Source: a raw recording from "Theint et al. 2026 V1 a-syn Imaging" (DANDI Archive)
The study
Lewy body dementias involve alpha-synuclein aggregates in cortical neurons and impaired visual perception. The authors inject primary visual cortex (V1) of Thy1-jRGECO1a mice with alpha-synuclein pre-formed fibrils, which seed aggregates, or a control solution, then image the awake mice through a cranial window over months.

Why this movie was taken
It is one of many recordings collected to measure spontaneous and visually evoked activity. Mouse 328, head-fixed, upper layers of V1, 5 months after injection; whether it got fibrils or control is not stated. Two-photon imaging of jRGECO1a, a red calcium indicator that brightens in neurons and their processes when they fire; it does not report aggregates. By protocol, gratings in one of 8 directions drift for 1 s, then 3 s of gray screen; onsets and directions are not in the file. Left: fluorescence. Right: the same field as dF/F against each pixel's 30th percentile, black 0% to white +80%; faint flickering grain is photon noise. 150 frames, 0 to 59.6 s, 0.4 s apart, each averaging 4 raw frames (10 Hz), so brief events are blurred. Rigidly aligned; motion in depth remains. Pixels 1.1 µm. This is an excerpt of a longer recording.

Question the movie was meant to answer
Which cells or processes change in brightness during grating presentation, when, how strongly, and how are they distributed?

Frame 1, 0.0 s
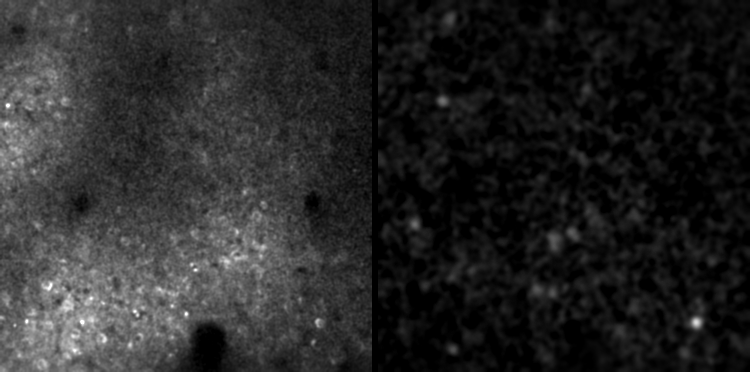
This is a patch of upper-layer primary visual cortex in an awake mouse, where Thy1-driven jRGECO1a labels mainly excitatory pyramidal neurons. Several cell bodies appear as small rings because the indicator fills the cytoplasm but is largely excluded from the nucleus. The haze between them is neuropil, the mesh of dendrites and axons, and the dark gaps and broad dim zones are probably blood vessels and their shadows. A few compact, very bright points could be processes or indicator accumulated in lysosomes, which is known for jRGECO1a [PMC4846379], so brightness alone does not mean firing.

Spikes open voltage-gated calcium channels, and the calcium that enters binds the indicator, which brightens quickly. In V1 of Thy1-jRGECO1a mice the signal then halves in only about 110-180 ms [PMC6181368], so a cell that stops firing can be near baseline one 0.4 s frame later. In mouse V1, neurons tuned to different directions are intermingled, so each grating should recruit a scattered, sparse subset. The experiment asks whether fibril-seeded synuclein pathology alters that recruitment; this mouse's treatment is unknown.

At this moment the network is mostly quiet. One ring-shaped neuron is clearly above its baseline, and a handful of other cells or processes, well separated or in loose pairs, are weakly raised, while the neuropil shows no shared rise. This could be spontaneous firing or the tail of an earlier response.

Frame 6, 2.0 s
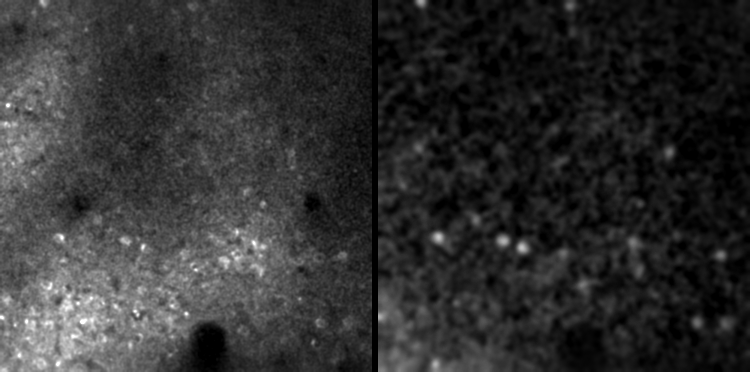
Several neurons fire in turn over this interval, each in a brief burst rather than as one synchronous volley. The ring-shaped neuron active at the start fades by 0.8 s, as expected when calcium is pumped out and leaves the indicator, then brightens again at 1.6 s. At 1.2 s two well-separated cells flash, one beside the large dark vessel-like gap, and both are near baseline one frame later. At 1.6 s two more respond strongly. The stronger has dropped by over a third by 2.0 s, just as its close neighbour rises, so even adjacent cells differ in timing.

A diffuse brightening peaks at 1.2 s across the sparsely labelled zone. It adds nearly the same light to dim and to densely labelled tissue, so it is probably stray light or another shared offset rather than neuropil calcium. From 1.6 s the change is different: neuropil in the densely labelled corner rises by about 17% while the sparse zone falls back, probably from shared activity in dendrites and axons there. This could be a grating recruiting scattered tuned cells and local neuropil, or spontaneous firing; without stimulus times, one event cannot separate them.

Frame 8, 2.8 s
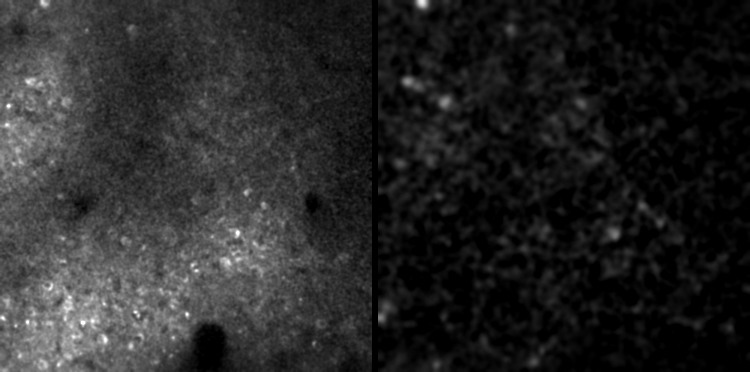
The neurons that fired around 2 s fall silent, and activity narrows to a different set of cells. In the close pair, the earlier-firing neuron is near baseline by 2.4 s, while its neighbour stays strongly raised, then loses its signal by 2.8 s. At the indicator's known half-decay of 110-180 ms [PMC6181368], a single 0.4 s frame is long enough for that loss once spiking stops. The ring-shaped neuron fades too, and the diffuse neuropil rise in the densely labelled corner subsides, so cells and local neuropil return to rest together within about 1 s of the 1.6 s onset, as they would after a brief shared input.

Meanwhile, a cell at the field's edge, already raised since 1.6 s, strengthens, and two or three cells in the densely labelled edge patch are raised with weak local neuropil. A faint beaded line near one small dark vessel-like spot may be a dendrite or axon. The set of raised cells has changed, so different neurons are probably taking turns, though a small contribution from tissue movement cannot be excluded.

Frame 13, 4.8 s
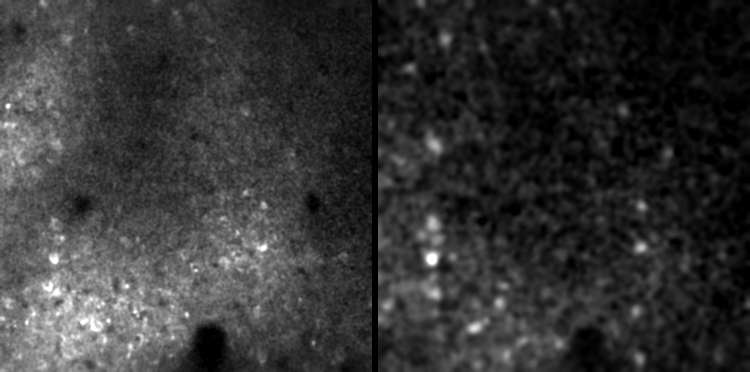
The local circuit passes from near silence to its broadest rise so far. By 3.2 s the cells raised at 2.8 s are almost back to baseline, and through 4.0 s only isolated weak signals appear. The whole field is also dimmer then, by roughly 10% in sparse and dense areas alike, so part of this blankness is a shared brightness drop rather than extra silence. At 4.4 s scattered cells brighten. By 4.8 s a mostly different, larger set is raised, led by one neuron at the border of the densely labelled corner with weaker cells nearby, plus a few in the other dense patches.

Neuropil around them also rises broadly, by about 24% in the corner against 8% in the sparse zone. The rise scales with how densely the tissue is labelled, as calcium in many dendrites and axons would make it, and unlike the uniform brightening at 1.2 s. It comes about 3.2 s after the earlier corner rise. A grating or a spontaneous shift in cortical state could recruit cells this way.

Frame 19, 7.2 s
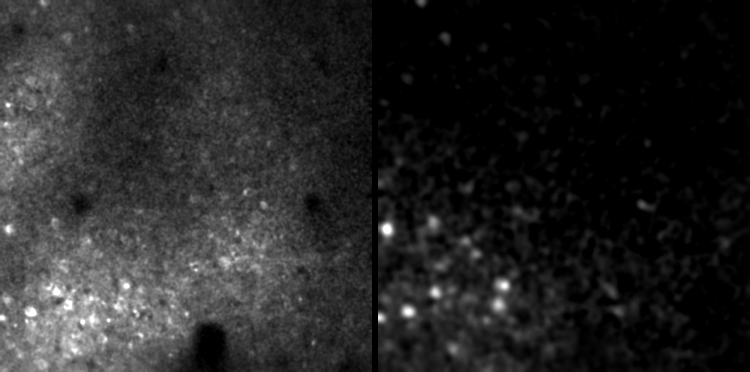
The local circuit stays active in one long bout, but its active set changes repeatedly. The neuron at the border of the densely labelled corner stays at the +80% display limit at 5.2 s as several corner cells join it, is near +70% at 5.6 s, then holds at roughly +35% from 6.0 to 6.8 s before waning. Because the indicator clears within a frame or so, that plateau suggests continued slower spiking rather than a single decay. At 5.6-6.0 s the two neurons that had fired at 1.6-2.0 s are raised again, more weakly (about +35-40%), 4 s after their first response, which is the stimulus cycle length.

Neuropil rises across much of the field at 6.0 s, in proportion to labelling, probably through shared input or a cortical state change. By 6.4 s it is strongest in the corner, about 31% up, where a different group of somata brightens to the display limit and then fades over the next 0.4-0.8 s.

By 7.2 s this haze subsides, leaving a few bright cells, including a new one at the field's edge. Several corner cells raised at 5.2 s and weaker at 6.0 s are bright again at 6.8-7.2 s, probably having fired again. The bout began before the 4 s repeat was due and outlasts a 1 s grating, so spontaneous activity probably adds to any response.

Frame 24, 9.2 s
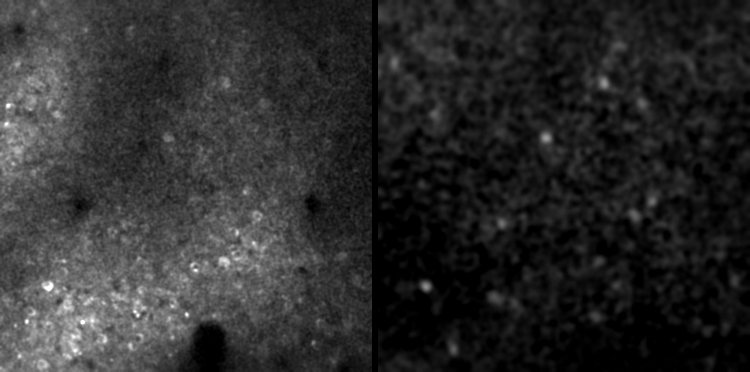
The local circuit falls nearly silent, then a different, widely scattered set of cells rises weakly. Most corner cells raised at 7.2 s drop sharply by 7.6 s together with their neuropil, while the edge neuron stays strong, dims at 8.0 s and is near baseline by 8.4 s. The joint drop in the corner fits shared input ending, and the edge neuron's later decline fits its own firing outlasting it. One other corner neuron brightens at 8.0-8.4 s and is almost quiet by 8.8 s, when little activity remains.

At 9.2 s a corner ring cell and several cells in the sparsely labelled zone brighten, with a diffuse rise of about 18% across that zone against 2% in the corner. The added light is nearly the same in dim and in densely labelled tissue, and small additions over dim tissue look large in dF/F. As at 1.2 s, 8 s earlier, this diffuse part is therefore probably stray light or another shared offset, not neuropil calcium, whereas the scattered somata can be real firing.

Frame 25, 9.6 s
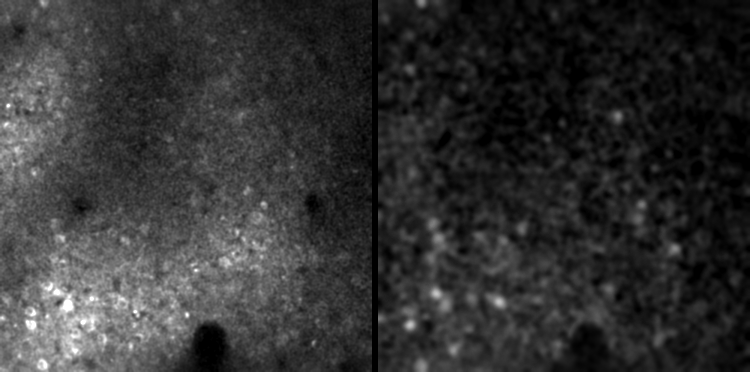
The densely labelled corner switches on within one frame. Three or four of its neurons are now clearly raised and several others weakly so, over a diffuse neuropil rise of about 20%, while the scattered cells raised at 9.2 s are mostly back near baseline. Unlike the diffuse brightening at 9.2 s, this rise scales with labelling density, as shared excitation of the corner's cells and their dendrites and axons would produce.

The swap is fast but within reach of the indicator: with a half-decay of 110-180 ms [PMC6181368], cells that stop firing can lose most of their signal in 0.4 s, and sparse-zone cells that are faint at rest then fade from view. The vessel-like gap keeps its outline and the unchanging tissue structure looks the same in both frames, so movement in depth is unlikely to explain it. The corner also began to rise at 1.6 s, exactly two 4 s stimulus cycles earlier, and its neuropil was up at 5.6-6.0 s in between. That makes a grating-evoked response plausible, with neighbouring cells joining at different strengths.

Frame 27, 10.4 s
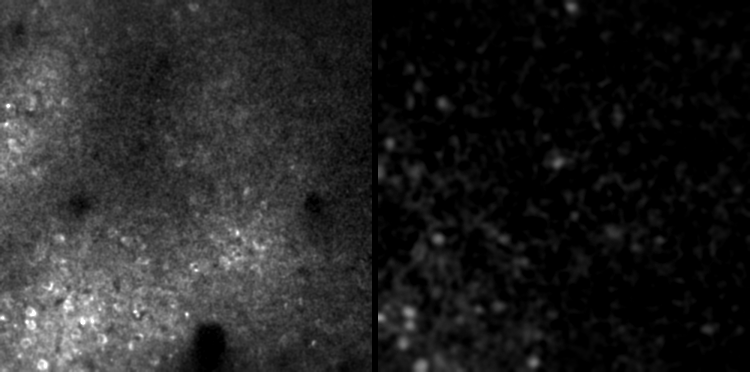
The local circuit reaches the peak of a recurring response, then quiets. At 10.0 s two neurons along the upper border of the densely labelled corner and one in the sparsely labelled zone brighten strongly, while the two strongest mid-corner cells from 9.6 s are fading. The two border neurons are the same pair that fired at 1.6-2.0 s and, more weakly, at 5.6-6.0 s. Their return at 4 s steps, each time with raised corner neuropil, matches the stimulus cycle and suggests grating-evoked drive, although onset times are missing and three repeats are few.

By 10.4 s the border pair and the sparse-zone cell have dimmed, as expected from brief spike bursts followed by calcium clearance. Neuropil falls to near baseline over most of the field, leaving only a weak rise in the corner, so the whole response lasts about 1 s, close to the length of a grating. A close pair at the corner's outer edge and a cell at the opposite field edge stay raised, so the quieting is not uniform.

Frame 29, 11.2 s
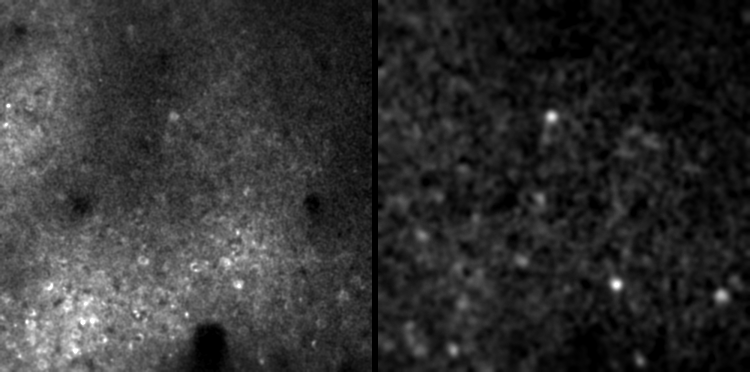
The local circuit falls quiet again, then three widely separated neurons fire strongly over a weak rise across most of the field. At 10.8 s the close pair at the corner's outer edge has faded, and only a few weak signals remain along the corner's upper border, nearly as little activity as at 3.2-4.0 s.

The three strong cells at 11.2 s, at about +55 to +75%, were at baseline 0.4 s earlier: one in the sparsely labelled zone, one below the other dense patch and one further toward the field's edge. The first has a faint tail, probably a dendrite sharing its calcium rise.

The diffuse rise at 11.2 s, about 12-14%, is larger where labelling is denser, so shared input or arousal acting on neuropil could produce it. It falls between the 4 s repeats of the corner response, and the border pair that marks those repeats stays low, so spontaneous activity is the likelier source.

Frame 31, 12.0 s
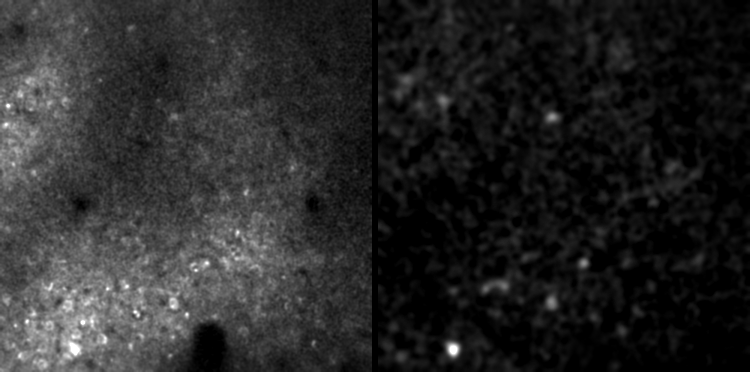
The local circuit quiets, but one neuron low in the densely labelled corner keeps gaining calcium. It is near +45% at 11.2 s, +60% at 11.6 s and at the +80% display limit at 12.0 s, the strongest signal in the field, while neuropil around it falls to near baseline. Repeated spikes adding calcium faster than the cell clears it would give this climb, and the fading neuropil argues against a shared brightness change.

The sparse-zone neuron dims in steps over the same 0.8 s, from about +67% to +41%. That is slower than the indicator's own decay, so it probably kept firing at a falling rate. The other two strong cells of 11.2 s vanish within one frame, as expected if their bursts simply ended: 0.4 s is two to four half-decays [PMC6181368], and both cells are faint at rest, so they also fade from the raw fluorescence.

By 12.0 s another corner soma and a short arc, perhaps a cytoplasmic rim or a process, are weakly raised. A faint line near one small vessel-like spot may be a dendrite or axon.

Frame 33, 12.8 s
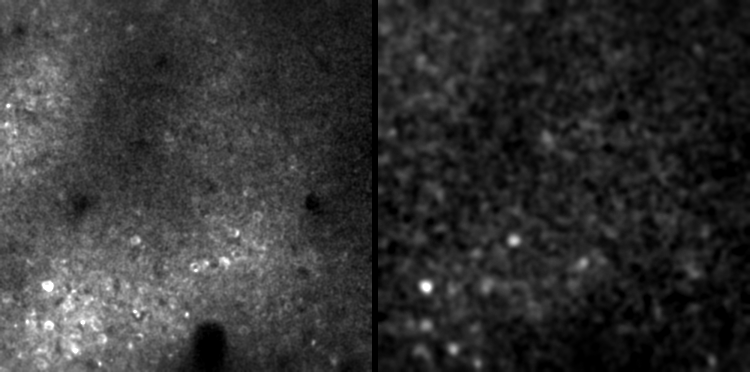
Firing passes from one neuron low in the densely labelled corner to others along its upper edge. The low neuron that had been gaining calcium to 12.0 s drops sharply to about +32% at 12.4 s as its burst ends, then rises again to about +49% at 12.8 s, so it probably fired a second, smaller burst. A neuron at the corner's outer edge brightens at 12.4 s, while neuropil is near baseline across the field, and reaches the display limit by 12.8 s, so it probably kept spiking. A ring cell above the corner is only faintly raised at 12.4 s, with a short tail that may be a dendrite, before brightening clearly.

By 12.8 s a weak, diffuse rise has returned and several low corner somata are raised, perhaps through shared input or arousal, with a shared brightness offset adding to it in the sparse zone. The arc and the other corner soma of 12.0 s, both only weakly raised, are gone by 12.4 s, which the indicator's rapid decay allows. These bursts fall between the 4 s repeats of the corner response, so they are probably spontaneous.

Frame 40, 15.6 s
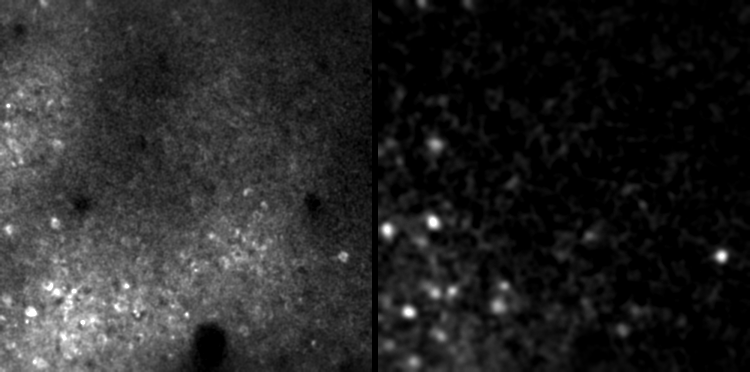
The densely labelled corner responds again and then stays active. Both strong cells of 12.8 s fall steeply by 13.2 s, within what calcium clearance allows, as a distant edge neuron brightens. At 13.6-14.0 s the corner's neuropil rises by about 14-17%, more than the sparse zone's, several low-corner somata and a field-edge cell respond strongly, and by 14.0-14.4 s the upper-border neuron that fired around 2, 6 and 10 s is raised for a fourth time. This 4 s spacing strengthens the case for grating-evoked input.

The activity then outlasts a 1 s grating. One neuron on the corner's upper border becomes strong at 14.8 s and holds through 15.6 s, while another low at its outer side, bright at 14.0 s and weaker at 14.4 s, is strong again and also holds, which fits repeated spiking. More corner somata join at 15.2 s; the brightest newcomer dims sharply by 15.6 s while its neighbour fades less.

By then sparse-zone neuropil is dark while corner cells stay raised, suggesting local rather than field-wide drive. The distant edge neuron, bright at 13.2 s and weak at 13.6 s, is raised again at 14.8 s and strong at 15.6 s, probably through renewed firing.

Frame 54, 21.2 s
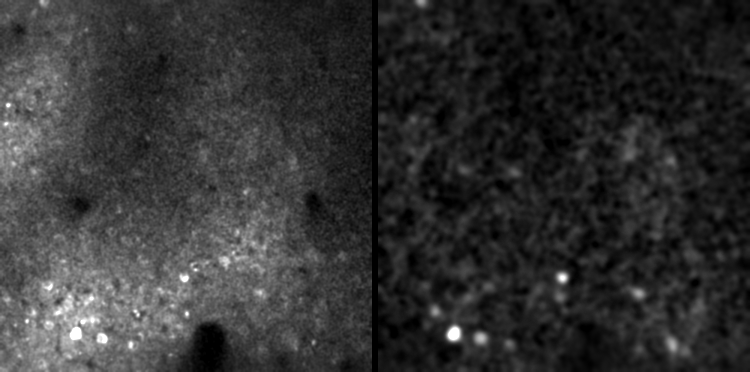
The local circuit alternates between quiet spells and short bouts of firing, each involving mostly different neurons. The corner group active at 15.6 s has mostly faded by 16.4 s, leaving scattered signals over faint neuropil. At 16.8 s one corner neuron fires strongly almost alone, and by 17.6 s little remains. At 18.0-18.4 s neuropil rises again, mainly in the corner, and two neurons at its outer edge reach about the display limit. The upper-border neuron raised around 2, 6, 10 and 14 s peaks at 18.0 s at about +65%, so the 4 s repeat continues and a grating probably drives this rise. By 19.2 s almost everything is at baseline.

At 20.0-20.4 s one corner neuron responds very strongly with only weak companions. It is near baseline by 21.2 s although its soma is still visible in raw fluorescence, as expected when a burst ends and calcium is cleared. Another low corner neuron is then strongest, with weaker neighbours, and a cell toward the other dense patch has been strong since 20.8 s.

These 20-21 s bursts fall before the next repeat is due, so they are probably spontaneous. The network therefore appears to mix a regular component with irregular single-cell firing.

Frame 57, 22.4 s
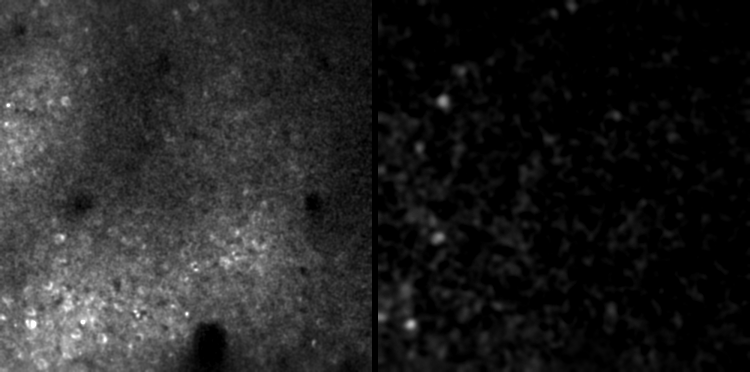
Firing leaves the low corner and passes to a small group between the densely labelled corner and the nearest small vessel-like spot, then wanes. The strongest neuron of 21.2 s falls to about +40% by 21.6 s, but its ring remains in raw fluorescence, so its burst probably ended. The strong cell toward the other dense patch also falls, from about +74% to +31%, a drop that calcium clearance alone would give.

At 21.6 s two neurons in the new group brighten strongly, one with a weaker close neighbour, over raised corner neuropil. They are the same border pair that fired together at 1.6-2.0 and 10.0 s, and this is one more 4 s step after 18.0 s. Grating-evoked input is now the best explanation for them, although onset times are not known. The isolated neuron drops steeply by 22.0 s, while the paired one stays strong and fades by 22.4 s, so a brief response in one and more prolonged spiking in the other share the same onset.

By 22.4 s neuropil is near baseline almost everywhere, probably because shared input has waned. A corner neuron and a cell across the vessel-like spot still brighten moderately, the latter having been faint at 22.0 s.

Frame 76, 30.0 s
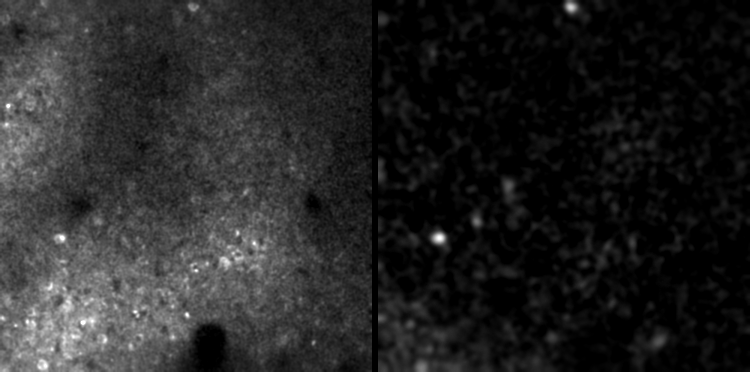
Firing passes through small, mostly different groups of neurons, but one cell beside the small vessel-like spot is recruited on schedule. This is the upper-border neuron seen since 1.6 s. It is fading from its 21.6-22.0 s response at 22.4 s, near baseline at 23.6-24.8 s, at about +54% at 26.4 s, silent at 28.8 s and at about +73% at 30.0 s. Eight responses now fall on or within 0.4 s of a 4 s rhythm, so a stimulus-driven input recurring with each grating is likely. Answering so many successive cycles suggests broad tuning or a response to stimulus onset.

Other firing ignores that rhythm. A corner neuron responds very strongly at 23.6 s, weakens to about +48% by 24.4 s, returns to its peak at 25.2 s and is near baseline by 26.0 s, two bursts between responses. Another low-corner neuron is strong at 26.0-26.4 s.

A diffuse brightening at 24.8-25.2 s shows in the sparse zone but not the corner; it adds similar light to dim and dense tissue, so it is probably a shared offset rather than local input. The circuit is nearly silent at 27.6 s, and at 28.8 s activity is confined to a few cells outside the corner. By 30.0 s an edge neuron is strong and low-corner neuropil rises weakly, together with the recurring neuron.

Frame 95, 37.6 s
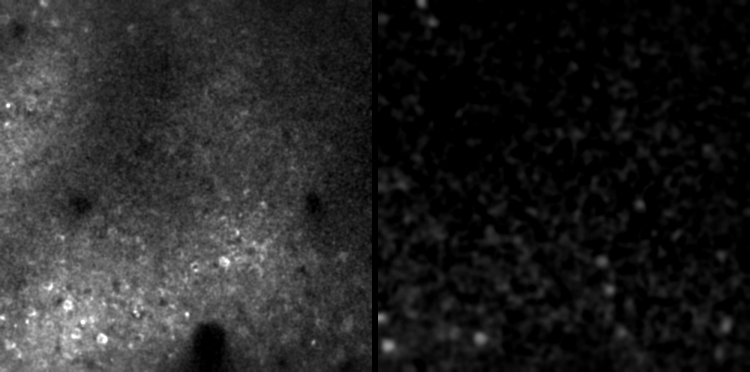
The local circuit keeps passing activity between small groups, and the cell beside the small vessel-like spot is recruited on schedule again. It fades after 30.4 s, is near baseline at 31.2-32.8 s, reaches about +49% at 33.6 s and +63% at 34.0 s, with a second neuron nearby at about +60%. At 37.6 s it is not yet clearly raised, but the next 4 s step is only just due, so this does not break the rhythm.

Other cells fire between these responses. Two low-corner neurons are strong at 31.6-32.0 s and fade by 32.4 s while neuropil is near baseline, favouring cell-specific firing over shared drive. A neuron toward the other dense patch reaches the display limit at 35.6 s and decays over the next frames, and the distant edge neuron is strong at 36.0 and 36.8-37.2 s.

Diffuse brightening at 34.8-35.2 s covers the sparse zone but not the corner. It adds nearly equal light regardless of labelling, so it is probably a shared offset and not neuropil firing; a similar one appears at 37.2 s. At 37.6 s that gives way within one frame to a modest rise in several corner neurons and their neuropil, the same order of events as at 9.2-9.6 s, and the start of a response would explain it.

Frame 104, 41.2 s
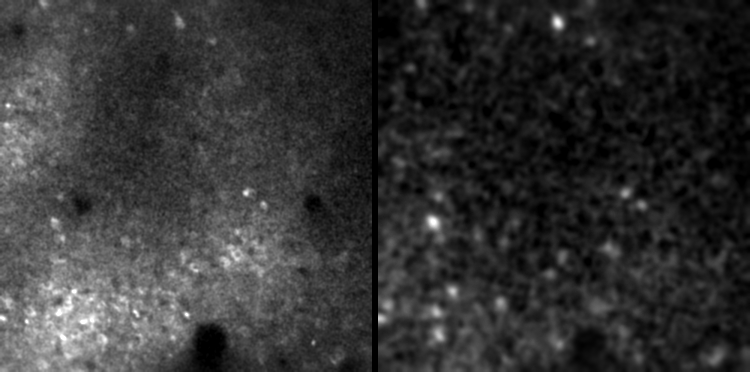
The local circuit passes activity through scattered neurons, nearly falls silent, then enters a broader rise. The strong neuron on the corner's upper border at 38.0-38.4 s is the recurring cell beside the small vessel-like spot: it reaches about +57%, is weak at 38.8 s and at baseline by 39.2 s. This is 4 s after its 34.0 s response, so it follows the stimulus-length rhythm for another cycle, and the low-corner neuropil is modestly raised with it.

Three separate neurons respond at 40.0 s and are weak or back at baseline by 40.8 s. One of them is the recurring cell's usual partner, firing here off the rhythm, so that neuron also fires spontaneously or to something else. Two neurons near the other dense patch are more persistent: one is raised from 38.8 s, the other joins at 40.4 s, and both are still visible at 41.2 s, probably through repeated spiking.

By 41.2 s neuropil rises across the field, most in the corner at about 20%, with several somata there and two strong neurons outside it. The rise scales with labelling density, so shared input or arousal acting on neuropil is plausible. One strong cell near the corner-side vessel-like spot is a close neighbour of the recurring cell, about 18 µm away, not that cell itself.

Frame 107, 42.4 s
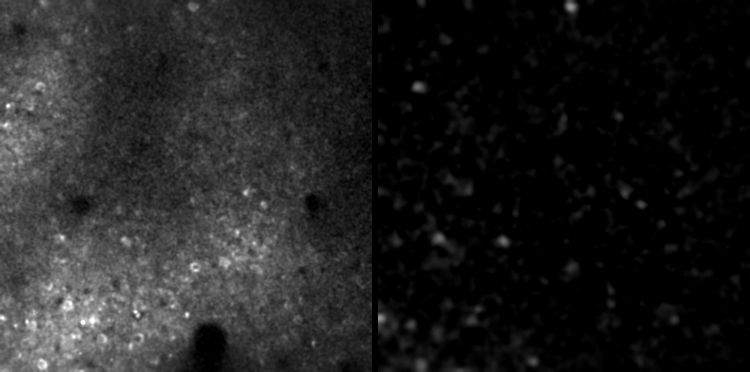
Firing narrows from the broad rise at 41.2 s to a small cluster between the corner and its small vessel-like spot, then most activity drops away. At 41.6 s, three closely stacked neurons and a fourth to one side are raised there, while two low-corner neurons are strong and neuropil elsewhere is already falling. By 42.0 s the middle of the stack and the side neuron have strengthened as the other two fade, so neighbours again differ in timing. The middle and side neurons are the recurring pair, peaking together 20 s after their 21.6-22.0 s response, on the same 4 s rhythm. The pair near the other dense patch diverges too: its weaker member becomes the stronger, which points to separate spike bursts.

By 42.4 s the middle and side neurons are much dimmer but remain detectable in raw fluorescence, consistent with firing ending and calcium clearing. Corner neuropil drops from about 17% above baseline to near zero in the same frame. The cluster and neuropil thus rise and fall together within about 1 s, as a response to a 1 s grating would. A newly raised soma in the densely labelled edge patch probably reflects separate firing.

